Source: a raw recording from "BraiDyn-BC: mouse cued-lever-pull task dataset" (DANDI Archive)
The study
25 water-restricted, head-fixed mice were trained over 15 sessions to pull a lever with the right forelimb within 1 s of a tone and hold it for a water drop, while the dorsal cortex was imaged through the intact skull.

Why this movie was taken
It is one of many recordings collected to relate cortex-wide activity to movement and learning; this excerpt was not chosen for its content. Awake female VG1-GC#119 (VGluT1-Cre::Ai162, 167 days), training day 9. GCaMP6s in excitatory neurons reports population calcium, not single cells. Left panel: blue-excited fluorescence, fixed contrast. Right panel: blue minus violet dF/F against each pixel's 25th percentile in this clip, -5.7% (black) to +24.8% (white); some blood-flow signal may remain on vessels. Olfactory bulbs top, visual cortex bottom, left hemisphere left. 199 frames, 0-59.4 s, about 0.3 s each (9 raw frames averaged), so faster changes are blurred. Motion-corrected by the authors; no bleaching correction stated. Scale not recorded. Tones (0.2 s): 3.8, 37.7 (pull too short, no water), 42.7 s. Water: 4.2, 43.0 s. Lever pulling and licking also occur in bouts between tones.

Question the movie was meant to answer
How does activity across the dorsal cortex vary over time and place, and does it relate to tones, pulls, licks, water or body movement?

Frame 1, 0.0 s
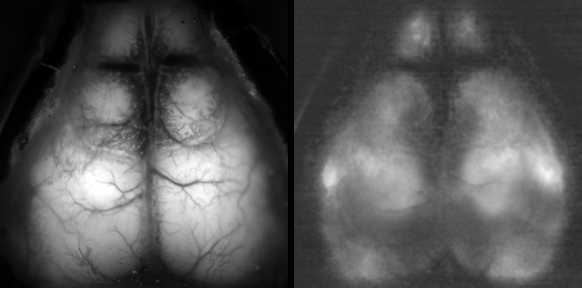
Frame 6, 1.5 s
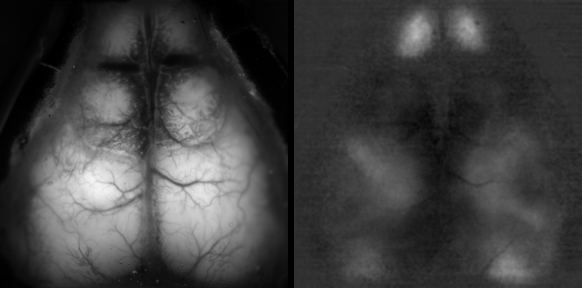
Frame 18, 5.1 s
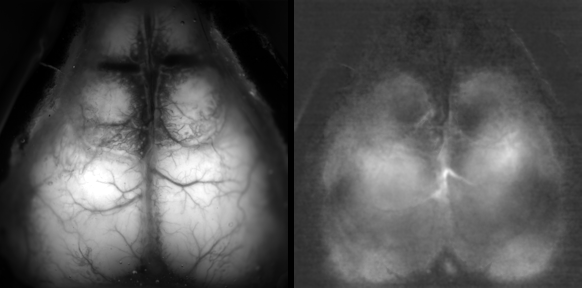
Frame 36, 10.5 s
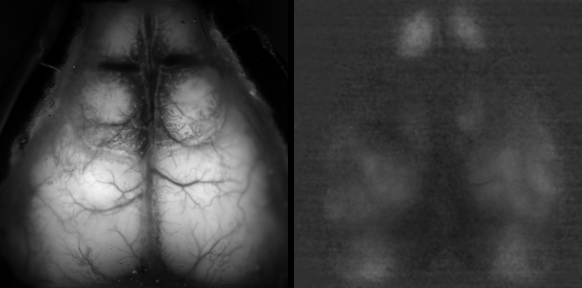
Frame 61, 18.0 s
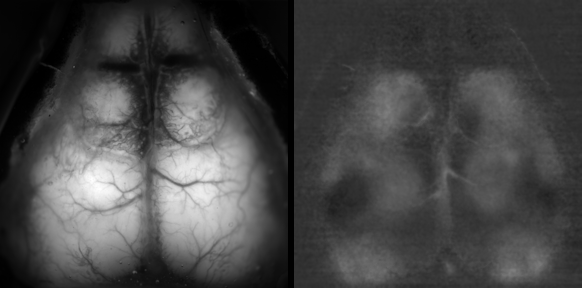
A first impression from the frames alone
Actions vary in length but rests are stereotyped, and each tone comes about 3.3-3.6 s after the last action, so the mouse may trigger or predict tones by waiting. The action times in the notes put the tones 3.6 s (0.2 to 3.8 s), 3.4 s (34.3 to 37.7 s) and 3.3 s (39.4 to 42.7 s) after the previous pull and lick ended. Uncued actions restart earlier, about 1.7-3.2 s after the previous pull (9.1 to 11.5, 14.1 to 17.3, 20.3 to 22.9, 23.5 to 26.4, 27.4 to 30.4, 46.5 to 48.2, 48.7 to 51.0, 52.2 to 55.2, 55.9 to 58.9 s). Action length ranges from about 0.5 to 5 s. One inference is that tones are withheld until the lever has been still, so self-initiated bouts are early pulls that reset a wait. The quiet, medial and frontal states between bouts could then be waiting, timing or anticipation. Another is that each new action waits for the cortex to recover from its post-action trough. The background states no waiting rule, and there are only three tones.

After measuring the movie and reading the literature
Tones wait for a still lever, by design
In all 13 cases where a tone followed a lever pull, it came 3.3-3.9 s after release, because the task is programmed to restart a 3-4 s wait whenever the mouse pulls early; whether the mouse predicts the tone is untested.

Two needed tests could not be run: whether rest timing changes with training, and whether elapsed wait can be separated from post-movement decay. So anticipation stays open.

What is seen: each tone depends on the lever. In five task movies all 13 tones preceded by a pull came 3.3-3.9 s after it ended, a window that covers about 2% of clip time in the four movies with frequent pulling. In a mouse that mostly missed tones, 7 of 7 tones after a miss came 4.2-4.9 s later, matching a 1 s response window plus 3-4 s, while its spontaneous pulls pushed tones back. Two of 22 tones could not be tested. Many pulls between tones did not lengthen the final wait, and delays are tighter from release than from onset. The Methods give the cause: a random 3-4 s interval, extended by another 3-4 s after any pull. The reader's inference was right, but it is the experimenters' rule.

Rests are partly as described. Uncued rests here vary less than actions (CV 0.23 against 0.97). Tones cap them at about 4 s, and the bout list appears to merge gaps under about 1 s: other listings with such gaps have CV 0.64-0.68, falling to 0.19-0.25 when merged. Those limits do not explain everything. Over 39 rests in four movies the mean CV is below a constant-hazard null with a 1.05 s floor (p=0.003) or 1.2 s floor (p=0.03), though not 1.4 s (p=0.15). The chance of pulling is low before 2 s, then about 0.3 per half second to 3.5 s. A refractory period after action is the plainest account; a learned wait is possible. The same mouse without tones paused 1.1-12.1 s, but that session also lacks thirst and reward.

Cortical activity fell in 43 of 44 task rests, and the midline became relatively brighter in 38 of 44, including other mice, with a smaller size. Differential decay or vessel signal could do this. Activity 0.6-1.5 s after release did not predict how long the rest lasted (rho 0.15-0.20, p 0.28-0.39). At 1.8 s there was a trend (rho 0.38, p 0.07) for lower activity to precede sooner pulls, opposite to a recovery gate. Correlations near 0.3 would usually be missed.

The nearest opened paper, PMC9671502, already reports mice learning a 3 s lever lockout with cortex falling before the next pull. Verdict: real timing, explained by a published rule; the neural extensions remain undecided in this small excerpt.

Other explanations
1. Learned timing of the wait, or pulls made just ahead of the expected tone. For: rests more regular than constant hazard over 4 movies (p=0.003 or 0.03), hazard rising from 0.04 to 0.27-0.38, long gaps without the task. Against: hazard roughly flat from 2 to 3.5 s and 0.15 (2 of 13) after, and the excess regularity vanishes with a 1.4 s floor (p=0.15). The needed comparison (day 1 against day 15, all sessions, raw lever) cannot be run here. About 30%.
2. Next action waits for recovery from a trough. For: deeper trough with longer gap (rho -0.59, p 0.07 main; -0.66, p 0.02 in the rest recording), expected from later cutting. Against: level at 0.6-1.5 s after release does not predict the rest (pooled rho 0.15-0.20, n 32-39, p 0.28-0.39). At 1.8 s rho 0.38, n 27, p 0.07: lower activity, sooner pull, the opposite of a recovery gate. Power is good for r=0.7 (98-100%), 74-88% for 0.5, poor for 0.3. About 7%.
3. Tone needs body stillness or no licking. 2 tones close to licks argue against; Methods name only the lever. About 2%.
4. Chance. 13/13 in a window covering about 2% of clip time. Under 1%.
5. Medial brightness is a specific waiting state. For: rises in 38/44 task rests in 4 movies. Against: can follow simply from lateral activity decaying faster; small in 785 (+1.0) against +6.6 here; pre-tone and pre-uncued-pull values overlap, with 2-3 tones per movie; midline vessels. About 15%.

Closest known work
PMC12307678 (opened): same data, states the rule; no rest-interval or waiting analysis in the passages read.
PMC9671502 (opened in passages), nearest result: mice self-initiate lever pulls with a 3 s lockout after any pull; inter-pull intervals peak at 3 s in 4 of 6 mice; motor and limb wide-field signal falls as early as 5 s before rewarded pulls; authors warn that recent pulls shape the signal. Same: a pull-reset wait of about 3 s and falling cortex before the next pull. Differs: no tone, self-timed reward. Left as new here: at most the medial-over-lateral rise during task rests, unexplained.
PMC12005370 (not opened): waiting and premature responses in rats.
PMC13738511 (abstract only): cortical phase at a random cue predicts pulling.

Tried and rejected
Corrected: my first draft said rest regularity was not distinguishable from constant hazard and that the medial shift was weak or absent elsewhere. Pooled, the first is rejected at a 1.05 or 1.2 s floor (not 1.4 s), and the shift rose in 28 of 33 task rests outside the main movie.
Rejected: trough depth or latency as pull predictor (correlations in a check are expected from truncation). A check's decline measure reached p=0.03 in 753 only, one of many tests. Pre-tone against pre-uncued-pull state: too few tones.
Artefacts: frames average 0.3 s, but the event times are recorded separately, so averaging cannot make the tone pattern. The bout list and the 1 min excerpt can affect rest CV; the merge limit (about 1 s) is my inference. The per-pixel baseline cannot make a fall but sets its zero. Vessel signal could add to the medial contrast. PMC10492837 had no matching passage.

